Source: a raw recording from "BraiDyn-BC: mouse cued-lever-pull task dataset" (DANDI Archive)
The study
The collection links cortex-wide calcium imaging to behaviour while 25 water-restricted, head-fixed mice learn over 15 sessions to pull a lever with the right forelimb after a tone for water. The same mice were also imaged at rest and under sensory stimulation.

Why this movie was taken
It is one of the rest recordings, made after training day 1 with the animal satiated; no tones or rewards, lever free to pull. Female VGluT1-Cre::Ai162 mouse VG1-GC#119, 153 days old. Excitatory neurons express GCaMP6s, imaged through intact skull: population activity, not single cells. Olfactory bulbs top, visual cortex bottom, left hemisphere left. Left panel: blue-excited fluorescence, fixed contrast. Right panel: blue minus violet dF/F (reduces blood-flow signals; some remain on vessels) against each pixel's 25th percentile in this clip, -5.4% (black) to +25.8% (white). It is an excerpt of 0-59.4 s, 199 frames about 0.3 s apart, each averaging 9 raw frames, so faster events are blurred. Scale not recorded. Lever pulls: repeated 11.8-19.5 s, then 32.0 and 51.2-51.5 s. Licks: 3.3 and 32.0 s. Load-sensor body movement was above session average at about 10-22, 32-34 and 52-54 s. Not chosen for content; may be uneventful.

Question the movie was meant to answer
How does activity across the dorsal cortex vary over time and place at rest, and does it relate to spontaneous movements?

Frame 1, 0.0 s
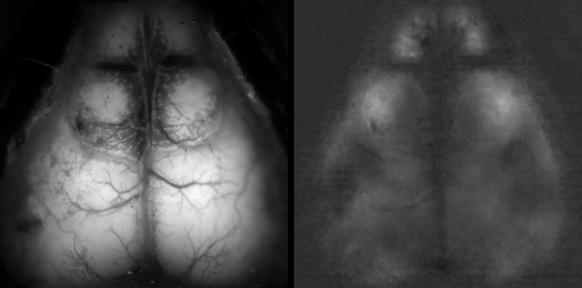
The dorsal cortex of this mouse is a bilateral sheet of densely connected excitatory neurons: frontal motor areas behind the olfactory bulbs, then somatosensory, retrosplenial (along the midline) and visual areas. When these VGluT1 neurons fire, calcium enters and GCaMP6s brightens, rising within a few hundred milliseconds and fading over about a second. Through intact skull, each point pools the cell bodies, dendrites and axons of many neurons, weighted toward superficial layers [PMC8608657]. Callosal and thalamic connections normally make the hemispheres vary together, while arousal and movement add broad activation in awake mice. The recording asks how much of this ongoing variation accompanies spontaneous movements when the satiated animal has no cue or reward.

At the start, activity is concentrated in anterolateral frontal cortex, about 10-11% above baseline on both sides. The olfactory bulbs are at about 5%, as is left posterolateral somatosensory cortex, while the other somatosensory, retrosplenial and visual areas are only modestly raised (about 2-4%). The near symmetry of the frontal patches suggests shared drive. In other mice this frontal region plans and drives licking [PMC8285666], and bulb activity can follow sniffing, so facial or respiratory activity is a possible source. No lick or lever pull is logged yet, and face movements are not shown. The raw fluorescence mainly reports expression and optical access, with vessels absorbing light.

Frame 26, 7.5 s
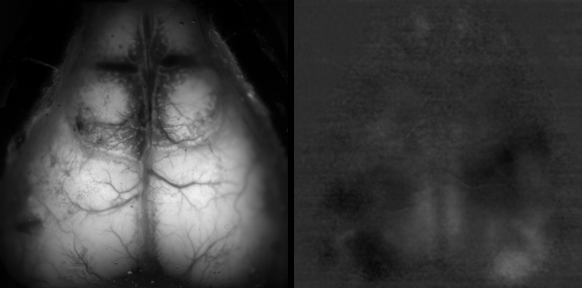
The resting cortex moves from an orofacial-like pattern to a posterior midline one without any logged body movement. The olfactory bulbs strengthen briefly at 0.6 s and are silent by 1.2 s, while the anterolateral frontal areas fade to less than half by about 1.5 s and linger weakly. The two then return in sequence: the bulbs rise first, at 2.7-3.0 s, before the lick logged at 3.3 s, and the frontal areas rise around the lick and peak at 3.6-4.2 s. The frontal timing supports the orofacial reading, though a single lick cannot separate motor command from sensory feedback. The bulbs' lead suggests that sniffing or another facial act came before the tongue movement, and the similar activity at the start had no logged lick.

As this subsides, visual cortex falls below baseline on both sides, far more on the left, and at 5.4 s small lateral patches, probably whisker-related cortex, activate on both sides together with frontal cortex. By 6.3 s retrosplenial cortex is active as paired bands along the midline (about 4-5%) while the adjacent somatosensory cortex is low, and this opposition persists, mainly on the right, at 7.5 s. In other mice, retrosplenial cortex often varies against sensorimotor areas during quiet rest, so this is probably internally generated network switching. A right posterior visual patch comes and goes with only a weak left counterpart, so the hemispheres are not always matched; its cause is unknown.

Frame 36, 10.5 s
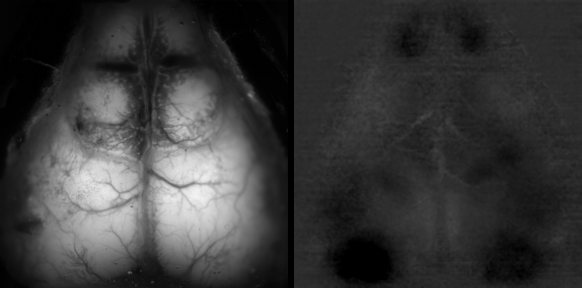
The cortex passes through a rapid front-to-midline sequence around the time body movement begins to rise. The retrosplenial bands weaken by 8.4 s. At 8.7-9.0 s the anterolateral frontal areas and the lateral strips behind them activate together on both sides, and by 9.6 s that gives way to medial frontal cortex joined with retrosplenial cortex, while the flanking somatosensory areas stay near baseline. This could reflect movement preparation, but also arousal or an unlogged facial movement; one sequence cannot decide.

No lick accompanies this frontal burst and the olfactory bulbs do not rise with it, which weakens my earlier link to licking and sniffing.

By 10.5 s most of the cortex is near or below baseline, with the bulbs and visual cortex lowest. Visual activity drops on the left first, at 9.6 s, then on the right. The movement record averages over 2 s, so the body may still be still at this moment even though the 10-12 s interval as a whole is above average. The faint vessel outlines are probably residual blood-flow signal.

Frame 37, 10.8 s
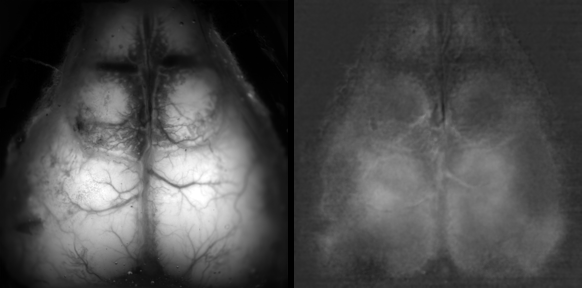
Broad activation now reaches the cortex within one 0.3 s step, about 1 s before the first logged lever pull. Body movement is above average for the 10-12 s interval, so this step probably falls close to movement onset, but a 2 s average cannot say which came first. Excitatory neurons in the somatosensory areas of both hemispheres rise most, to about 9-11%, with the strongest patch in left posterolateral somatosensory cortex. Retrosplenial cortex and much of visual cortex also rise, as does medial frontal cortex more modestly, while anterolateral frontal cortex changes least.

The somatosensory emphasis fits feedback from moving limbs and trunk, probably on top of arousal-related input that, in other awake mice, raises much of the cortex around movement [PMC10238096]. Motor command signals could contribute too, and timing alone cannot separate these sources. The olfactory bulbs recover from their trough, and so does visual cortex, unevenly: its left posterior part stays lowest while right lateral cortex rises. Sharper vessel edges suggest a residual blood-flow signal, which does not explain the smooth bilateral increase.

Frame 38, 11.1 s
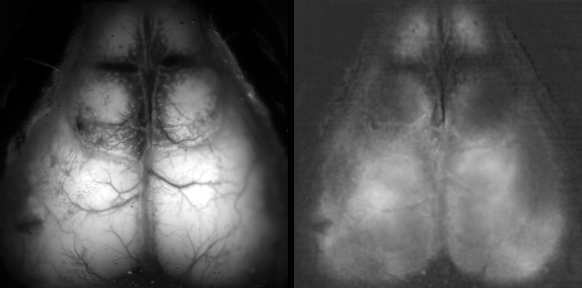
The movement-associated activation keeps building across the posterior cortex and now recruits the olfactory bulbs and medial frontal cortex, while anterolateral frontal cortex stays low. The bulbs, below baseline at 10.5 s, climb from about 2% to 7% in this one 0.3 s step, still less than half of the somatosensory level of about 15%. Mitral and tufted cells express VGluT1, so their firing probably contributes, and in other mice arousal and movement often bring faster sniffing. Breathing is not logged, so that link is a guess.

In somatosensory cortex the activity rises on both sides but unequally: the left posterolateral patch remains strongest, whereas the right is raised more evenly, toward its front. Unequal sensory input from the two sides of the body or whiskers could produce this. Visual cortex also rises on both sides, including the left posterior part that had lagged, as does right posterolateral cortex.

The frontal lobe divides: a medial wedge beside the midline rises to about 9% on the left and 6% on the right, while anterolateral cortex stays near 3%. About 0.7 s before the first logged pull, this fits sensory feedback plus arousal, with medial premotor activity a possible contributor, rather than an orofacial motor command.

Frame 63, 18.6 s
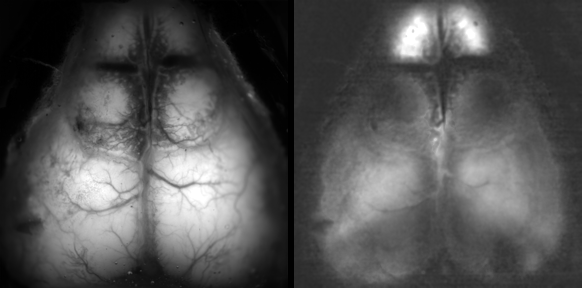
During the repeated lever pulls (from 11.8 s), the broad onset activation narrows into a sustained somatosensory response. Excitatory neurons there peak at about 12.0-13.5 s, most strongly in the left posterolateral patch, which reaches the top of the display, so its lead may be underestimated. They then decline but stay raised. Retrosplenial and medial visual cortex fall by about a third by 13.5 s and posterior visual cortex follows by about 16 s, so their rise was probably partly a transient arousal component. The band running from somatosensory into lateral visual cortex stays strongly active throughout.

The left bias fits feedback from the right forelimb, which crosses to the left hemisphere, but it began before the first pull and the right side is also strongly active, so whole-body movement probably contributes. It shrinks by 16-18 s although pulling continues, perhaps through sensory adaptation or weaker movement. Imperfectly corrected blood flow could add to this slow decline and probably explains the vessel-like midline signal.

The olfactory bulbs climb in waves, dipping at 14.1-14.4 s, reaching about 20% by 15.6 s and sagging before returning near the top of the scale at 18.6 s. This outlasts GCaMP6s decay, so their drive must be ongoing, probably sustained sniffing. Anterolateral frontal cortex stays low throughout (about 1-3%), but medial frontal cortex remains raised at about 4-9%, so pulling does not leave the whole frontal lobe quiet.

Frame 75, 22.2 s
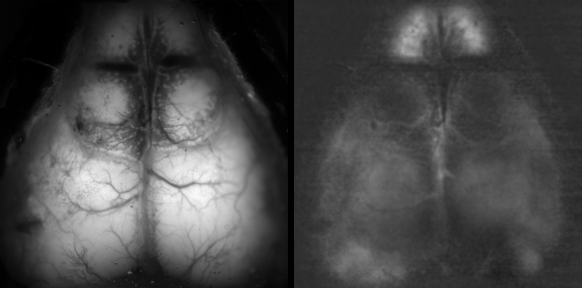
As the movement bout ends, the cortex leaves its somatosensory state, and the timing ties that state more to body movement than to pulling. Somatosensory activity rebounds slightly, by about 1%, on both sides at 18.9-19.2 s; because medial frontal cortex and the bulbs rise then too, this looks like a small general boost and says little about adaptation. Somatosensory neurons then fade but remain raised until 21.6 s, about 2 s after the last pull at 19.5 s. Slow GCaMP6s decay may explain part of this, but continued limb and trunk feedback is likely, because the signal then falls to half by 22.2 s, as body movement returns toward average. The left bias is small by now and nearly vanishes at 21.3 s, but a slight left lead is present again at 21.9-22.2 s, so loss of right-forelimb input does not fully remove it.

Left posterior visual cortex brightens as somatosensory activity falls, reaching about 8%, whereas on the right only a small posterior spot persists and the surrounding visual cortex sinks. This suggests a partial, one-sided switch of network state. The olfactory bulbs hold until 21.3 s and have halved by 22.2 s, roughly in step with the end of movement. The persistent midline signal follows vessels and is probably mostly residual blood flow.

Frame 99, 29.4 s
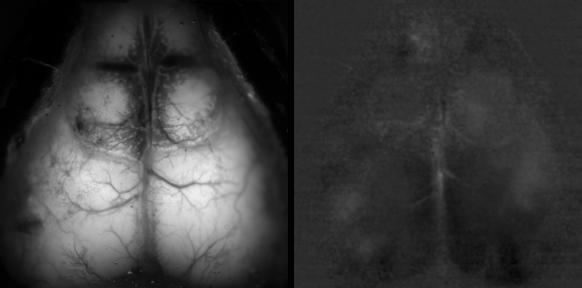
With the movement bout over, the resting cortex trades its limb-and-trunk somatosensory activity for brief lateral and visual episodes. The medial somatosensory areas are nearly faded by 23.4-24.6 s, as expected once limb feedback stops and GCaMP6s decays. The olfactory bulbs fall to near baseline by 23.7-24.3 s, so their drive outlasted movement by only about 2 s; they recover weakly afterward, mainly on the left.

Lateral cortex, probably whisker-related somatosensory cortex, stays active on the right at 24.3-24.6 s and is active on both sides by 25.2 s, through 27.0 s, while the medial areas and then retrosplenial cortex sink below or near baseline. The right patch is still active at 28.8 s. Whisking could drive this, but whiskers are not logged and spontaneous network activity is equally possible. Visual cortex varies separately: the right side dips at 23.1-24.3 s while the left fluctuates above baseline, both sides rise at 25.8 s, more on the left, and by 29.1 s both have fallen about 4-5% below baseline.

By 29.4 s most areas are near baseline. The midline vessel signal persists through these changes, supporting a blood-flow origin. Quiet cortex is therefore regionally active without logged movement, but more weakly than during the bout.

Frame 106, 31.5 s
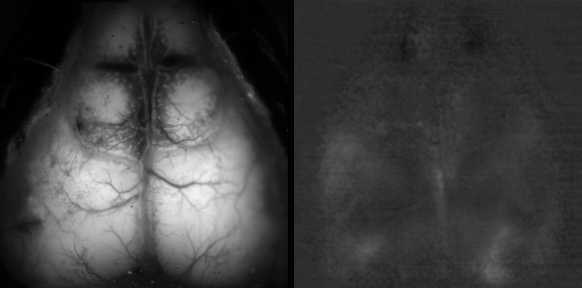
The quiet visual cortex fires a brief, nearly symmetric burst with no logged movement. Excitatory neurons in posterolateral visual areas of both hemispheres activate together at 29.7 s, remain active at 30.0 s, and are largely quiet by 30.6 s. Such tight matching suggests shared thalamic or callosal drive. An eye movement or blink could also trigger it, but eyes are not logged.

At 30.0 s medial frontal and retrosplenial cortex join in while lateral somatosensory cortex falls below baseline, repeating the opposition seen at 6.3-9.6 s and supporting a recurring network state. The diffuse glow flanking the midline exceeds the vessel outline, so part of it is probably neuronal.

The hemispheres then diverge: right posterolateral cortex drops below baseline, perhaps through inhibition after the burst, while left lateral somatosensory cortex rises. By 31.5 s small visual patches return on both sides, stronger and more medial on the right, and the bulbs are low. About 0.5 s before the next pull and lick, frontal cortex shows no clear preparatory rise.

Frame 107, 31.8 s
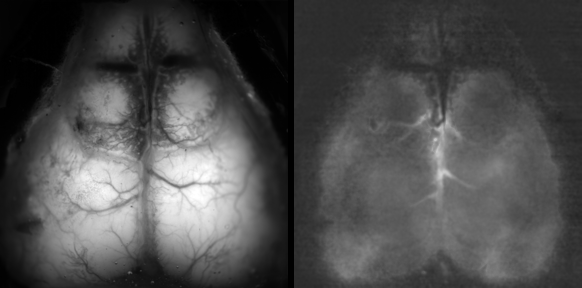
The cortex brightens nearly everywhere within one 0.3 s step as the mouse starts to move, around the pull and lick logged at 32.0 s. Because each frame averages about that long, it cannot show whether the rise leads or follows the movement. Such sudden, bilateral recruitment resembles the onset at 10.8 s and probably combines arousal, motor and sensory input. Excitatory neurons in posterolateral visual cortex and the lateral strips rise on both sides, with an added patch in right somatosensory cortex. Medial frontal and retrosplenial cortex rise about as much, anterolateral frontal cortex less, and the bulbs recover to slightly above baseline.

This time the midline sinus and its branches brighten most. That is not local firing: it is probably imperfectly corrected blood signal, since in other mice the large midline draining veins lose blood at the very onset of locomotion, before cortical vessels fill [PMC11931294], and less blood absorbs less light. Local activity-driven dilation would act more slowly and in the opposite direction. The same source may inflate the uniform part of the rise, whereas the patches that do not follow vessels are better evidence of neuronal activity.

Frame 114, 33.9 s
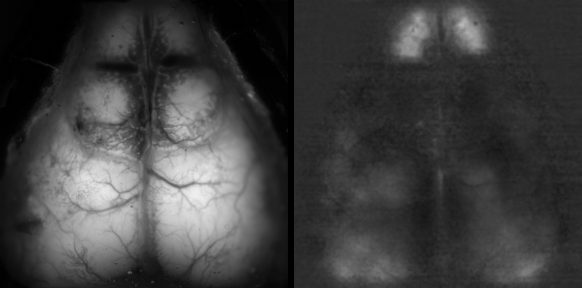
The cortex passes through a short version of the earlier bout: broad onset, somatosensory response, then visual activity as movement ends. Activation peaks at 32.1-32.4 s. Unlike the long bout, anterolateral frontal cortex takes a full part, reaching about 12-13% together with the lateral strips at about 15%. Since this movement included a lick and the long bout had none, that supports an orofacial role for both. The midline vessel signal falls by nearly half between those frames while the cortex stays raised, supporting separate origins and a brief change of venous blood volume.

The lateral strips, probably face and mouth somatosensory cortex, and the medial limb-and-trunk areas outlast the frontal rise. The lick could drive the former and body movement the latter. The medial response is stronger on the right although the right forelimb pulled, which weakens my earlier link between left bias and that limb; whole-body posture may matter more.

Retrosplenial cortex falls below its neighbours by 33.0 s. The olfactory bulbs climb more slowly, peaking at 33.3-33.6 s, consistent with sniffing that builds after movement onset. By 33.9 s somatosensory activity has nearly faded, just as body movement subsides, leaving posterior visual patches on both sides, whereas at 22.2 s they were mainly on the left.

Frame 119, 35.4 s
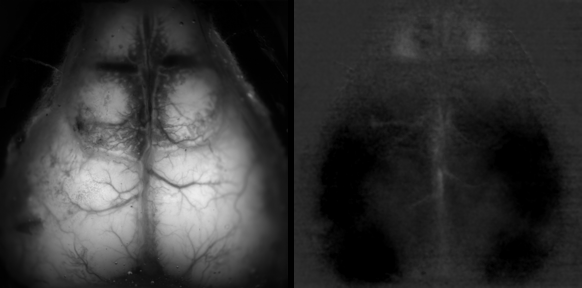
As movement subsides, the posterior and lateral cortex falls past its resting baseline into a deep bilateral trough. Lateral somatosensory cortex drops first, most on the right at 34.2 s and on both sides by 34.5 s. Visual cortex stays active longer, especially its right posterolateral patch, then falls on the left by 35.1 s and on the right by 35.4 s. This staggered order suggests that regions lose their drive separately.

Reduced arousal and movement-related input, perhaps with lingering inhibition, could quiet these excitatory neurons. The trough comes about 3 s after the activation peak, when activity-driven blood volume can be high, but the fluorescence falls about as much before blood correction as after it, so absorption is unlikely to be the main cause. Lateral and left visual cortex reach the bottom of the display, so their true depth is hidden; retrosplenial and medial frontal cortex fall only about 1-2% by 35.4 s, and vessels stand out along the midline.

The frontal pole rises very weakly (under 2%) on both sides at 34.8-35.1 s, without a logged lick, so the decline is not cortex-wide. The olfactory bulbs lose most of their activity by 34.5 s, consistent with sniffing easing soon after movement.

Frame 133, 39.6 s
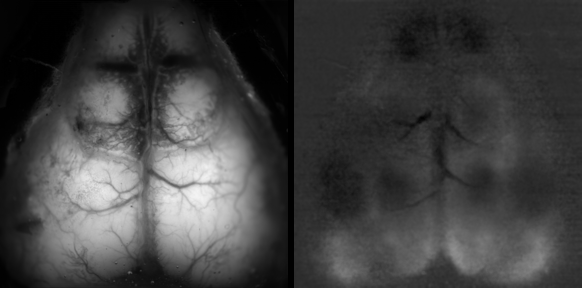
The cortex climbs out of its post-movement trough through a midline network state, then the visual areas activate with no logged movement. At 36.0 s lateral and visual cortex are still deeply low. At 36.3 s medial frontal and retrosplenial cortex jump together on both sides to about 3%, forming one continuous active band while the flanking somatosensory cortex stays about 4% below baseline. This repeats the pattern of 9.6 s, and the same state returns at 38.7 s, so it is probably a recurrent, internally coordinated mode of the network.

Lateral and left visual cortex recover by 36.9 s. That speed makes slow blood absorption a poor explanation, so the trough probably included a real pause in excitatory firing. The medial limb-and-trunk somatosensory areas remain low on both sides through 39.0 s, as expected without limb feedback, while the olfactory bulbs sink below baseline, probably with calmer sniffing.

Visual cortex fluctuates unevenly, with the right low at 37.2 s and the left at 39.0 s. By 39.6 s a broad posterior band, visual and retrosplenial, is active in both hemispheres, resembling the 29.7 s burst but wider. Shared thalamic drive, arousal or unlogged eye movement could cause it. The midline sinus and branches begin to darken at 39.3 s, just before the burst, probably as blood volume in the veins rises; the smooth posterior rise does not follow them.

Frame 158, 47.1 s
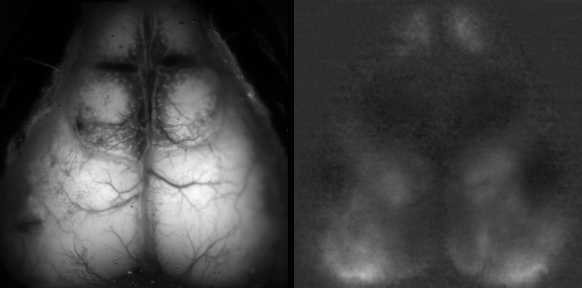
The resting cortex extends the posterior burst into its strongest visual activation so far, although body movement stays far below its session average. By 40.8 s excitatory neurons across both visual areas are strongly active, at about 15%, and the olfactory bulbs have jumped from below baseline to about 7-8%, while frontal cortex barely responds. An arousal surge with sniffing would fit, but small face, eye or limb movements could have gone undetected. The bulbs are quiet again by 42.0 s, whereas visual activity lasts longer, so the two are separately driven. The hemispheres also part: the right visual cortex is back near baseline by 43.8 s while the left stays near 8% until 44.1 s.

The medial somatosensory areas rise modestly and remain visible at 47.1 s, which weakens my earlier tie between them and overt limb movement. The lateral strips activate on both sides at 45.6 s and are silent again by 47.1 s, the right below baseline, as the posterior visual edge brightens to about 10%.

The midline vessels darken until about 43.5 s and recover over the next few seconds, fitting a slow rise in venous blood volume, perhaps partly following the burst.

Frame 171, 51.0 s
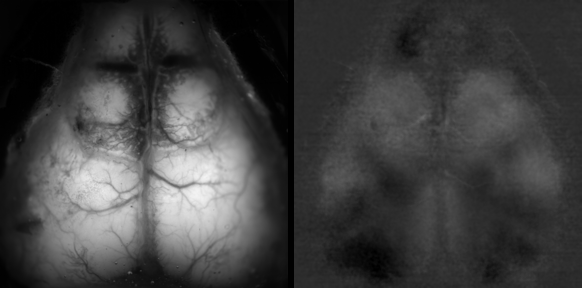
The cortex switches from a visual state to a frontal and retrosplenial one in the seconds before the pull logged at 51.2 s. The olfactory bulbs go quiet by 47.7 s, the left falling below baseline, while posterior visual activity lasts until about 49.2 s on the right but is mostly gone on the left by 48.6 s, again showing separate drive. Meanwhile the medial somatosensory areas fade, and at 48.0-48.3 s frontal patches, small lateral patches (probably whisker or neighbouring auditory cortex) and then retrosplenial bands appear on both sides, vanishing within about 0.3-0.6 s.

Retrosplenial neurons are active again at 49.5 s together with left medial frontal cortex. Visual cortex then sinks below baseline, most deeply on the left, so the two briefly vary in opposition, although they rose together at 39.6 s. Frontal activity, left-dominant at 49.2-49.5 s, becomes bilateral by 50.4-50.7 s, joined by the lateral patches, and reaches about 5% by 51.0 s.

Unlike before the 32.0 s pull, this frontal rise is already clear at 50.7 s and could be preparatory, but similar patches at 48.0 s led to no logged pull. The step at 51.0 s averages up to about the pull itself and its vessel edges are sharper, so command, arousal and early feedback cannot be separated there.

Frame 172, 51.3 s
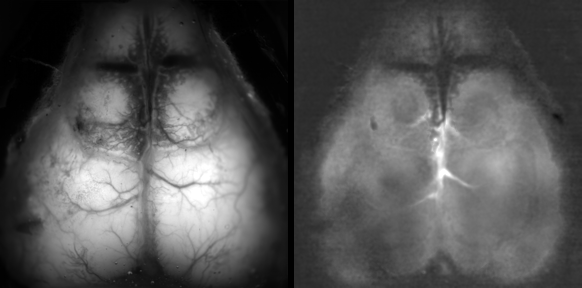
The cortex again brightens almost everywhere within one 0.3 s step, this time during the lever pull logged at 51.2-51.5 s. As at 10.8 and 31.8 s, movement onset probably brings arousal, motor and sensory input together. The load sensor is recorded here only as 2 s averages, and the 50-52 s value of 0.9 against a quiet level near 0.2 suggests that whole-body movement also began around this moment. Lateral cortex and retrosplenial cortex rise on both sides, and visual cortex climbs out of its trough, with the left remaining lower. The olfactory bulbs recover only modestly.

Right somatosensory cortex forms the strongest cortical patch although the right forelimb pulls, as at 31.8 s, further favouring whole-body posture or movement over a simple crossed-limb response. Frontal cortex was already raised at 51.0 s and is now one part of a general activation, at about 10-11%, consistent with preparation but not proof of it.

The midline sinus and its branches flare most, probably because blood leaves the large veins at movement onset rather than through firing, and this may inflate the uniform rise.

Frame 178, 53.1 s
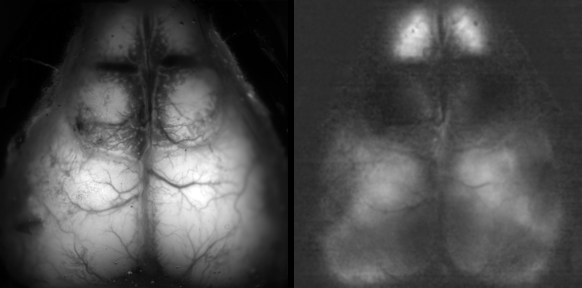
The cortex narrows from global recruitment to a two-sided limb-and-trunk somatosensory state while body movement continues, its third such sequence at movement onset. Excitatory neurons stay broadly active at 51.6 s, including the lateral strips, while the midline vessels lose their lead over the surrounding tissue, again separating the vessel pulse from the tissue response. Frontal cortex then fades steeply, and its anterolateral parts are back at about baseline by 52.8-53.1 s. Its activity therefore belongs to initiation and the brief pull rather than to ongoing movement.

The medial somatosensory areas remain raised with only slow decline, and the early right bias largely evens out by 52.2 s, fitting sustained feedback from both sides of the body. The posterior visual edges also stay active, while retrosplenial cortex is relatively low.

The olfactory bulbs began to recover with the cortex at 51.3 s but climb more slowly, reaching half their rise at about 51.9 s and a plateau by 52.2-52.5 s, as expected if sniffing quickens after movement starts.

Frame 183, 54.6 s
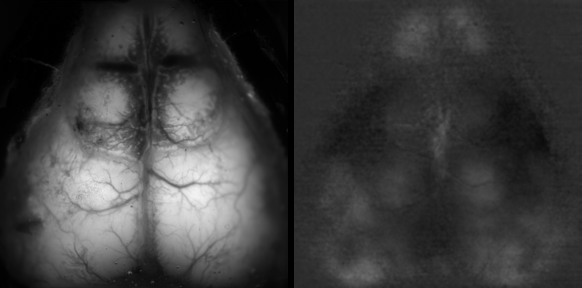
The cortex shuts down its movement state as body movement subsides at about 54 s, for the third time leaving mainly posterior visual activity. Limb-and-trunk somatosensory neurons have already weakened by 53.7 s, more on the left, fall to about 5% by 54.3 s and are only faintly raised by 54.6 s, consistent with feedback ending and GCaMP6s decaying. The right medial patch leads again at 53.4-54.0 s, so the right bias re-emerges during the decline.

Suppression moves backward and sideways: anterolateral frontal cortex is lowest at 54.0 s, then partly recovers on the left as lateral cortex sinks on both sides, more on the right. Withdrawn drive or inhibition could cause this. Visual activity persists on the left, while the right dips at 54.0 s and returns by 54.6 s.

The olfactory bulbs decline from 53.7 s, about 40% by 54.3 s, and then lose more than half of what remains by 54.6 s. They thus fall with the somatosensory areas, consistent with sniffing easing as movement stops. The midline vessel signal re-emerges as tissue activity fades.

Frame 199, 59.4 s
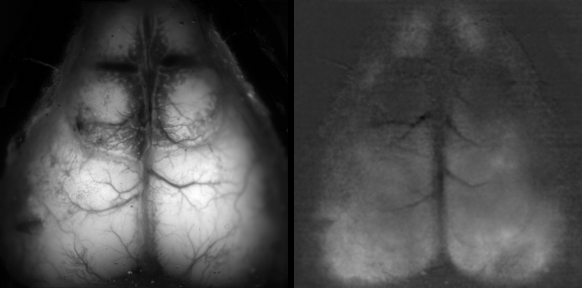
The resting cortex passes from its post-movement trough through somatosensory activity into another broad posterior activation, all without logged movement. At 55.5 s the medial somatosensory areas join the trough, deeper on the left, which lifts by 56.1 s as right visual and posterolateral cortex activate; the left visual cortex is suppressed at 57.0 s. From 57.3 to 58.5 s posterolateral somatosensory cortex, probably whisker- or trunk-related, is active on both sides, increasingly on the left, together with a left medial patch. Visual cortex meanwhile sinks below baseline, mainly on the right. The order then reverses, first in left visual cortex at 59.1 s: by 59.4 s visual excitatory neurons on both sides respond most strongly, retrosplenial and parietal cortex rise more evenly, and frontal cortex changes little.

The olfactory bulbs brighten strongly at 57.0-58.5 s, then halve by 58.8 s, before visual cortex rises. Unlogged sniffing and whisking could explain the first phase. The posterior burst resembles the one at 39.6-40.8 s, but there the bulbs rose with it, so their coupling varies.

The midline vessels darken again relative to the tissue, probably through altered blood signal. Movement onset recruited broad activity each time in this clip, and strong visual bursts also occur without logged movement; the clip ends here, so whether movement followed this last one is unknown.

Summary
Excitatory neurons in this mouse's dorsal cortex form a bilateral network, probably coordinated by callosal, thalamic and arousal inputs. GCaMP6s showed that network moving between regional states. At rest, activity shifted from anterolateral frontal cortex and olfactory bulbs (0-4 s) to retrosplenial bands (6.3 s), and a joint medial frontal and retrosplenial state recurred (9.6, 36.3 and 38.7 s). Around three movement onsets (10.8, 31.8 and 51.3 s), much of the cortex brightened within one 0.3 s step, the three largest such steps in the clip. Limb-and-trunk somatosensory activity followed, sustained through the longest bout (18.6 s), with the olfactory bulbs climbing more slowly than the cortex. Anterolateral frontal cortex joined the two short movements strongly (about 12%) but stayed low in the long pulling bout. As movement ended (22.2, 33.9 and 54.6 s), somatosensory activity faded and posterior visual activity remained; troughs followed the last two bouts, deep after the second. Visual cortex also activated without logged movement, briefly at 29.7 s, strongly at 39.6-40.8 s and again at 59.4 s. Midline vessels flared at the second and third onsets and darkened around the later posterior bursts, probably reflecting changing venous blood volume; in other mice the draining veins lose blood at locomotion onset [PMC11931294].

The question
Partly. Resting activity varied over seconds and by region, mostly in both hemispheres but often unequally. Movement accounts for part of it: all three logged bouts began with broad activation (10.8, 31.8 and 51.3 s), and sustained somatosensory activity followed body movement more closely than individual pulls (18.6 s; halved by 22.2 s). Substantial activity also occurred without logged movement, including the visual bursts at 39.6-40.8 and 59.4 s and retrosplenial activity at 6.3 s. Three bouts in one mouse, 0.3 s averaging, body movement known only as 2 s means, and unlogged face, eye and breathing movements prevent separating command, feedback and arousal. Frontal activity preceded the last pull (from 50.7 s) but not clearly the one at 32.0 s.

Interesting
1. The olfactory bulbs began to recover with the cortex but reached half their rise 0.3-0.9 s after somatosensory cortex in all three bouts and were near maximal at 18.6 s, yet they varied partly independently of visual cortex. Faster sniffing after movement begins could explain this. The lag is fairly certain, and two task recordings of this mouse show a similar 0.6 s delay; its cause is not. Record breathing with a nasal thermistor and block the nostrils.

2. Strong bilateral visual bursts occurred without logged movement (39.6-40.8 and 59.4 s). They could reflect arousal, eye movements or thalamic drive. The bursts are clear, but their independence from movement is uncertain, and the clip ends during the last one; add pupil and face video, test in darkness, and silence visual thalamus.

3. Right-forelimb pulls came with stronger right somatosensory activity at 31.8 and 51.3 s, the hemisphere opposite to a simple crossed response, whereas the long bout began left-biased. Posture or left-limb bracing may set the bias. Confidence is low with three bouts, and pulls in two task recordings of this mouse showed no consistent side; track all limbs and compare many pulls, using a GFP-only control to exclude blood-signal asymmetry.

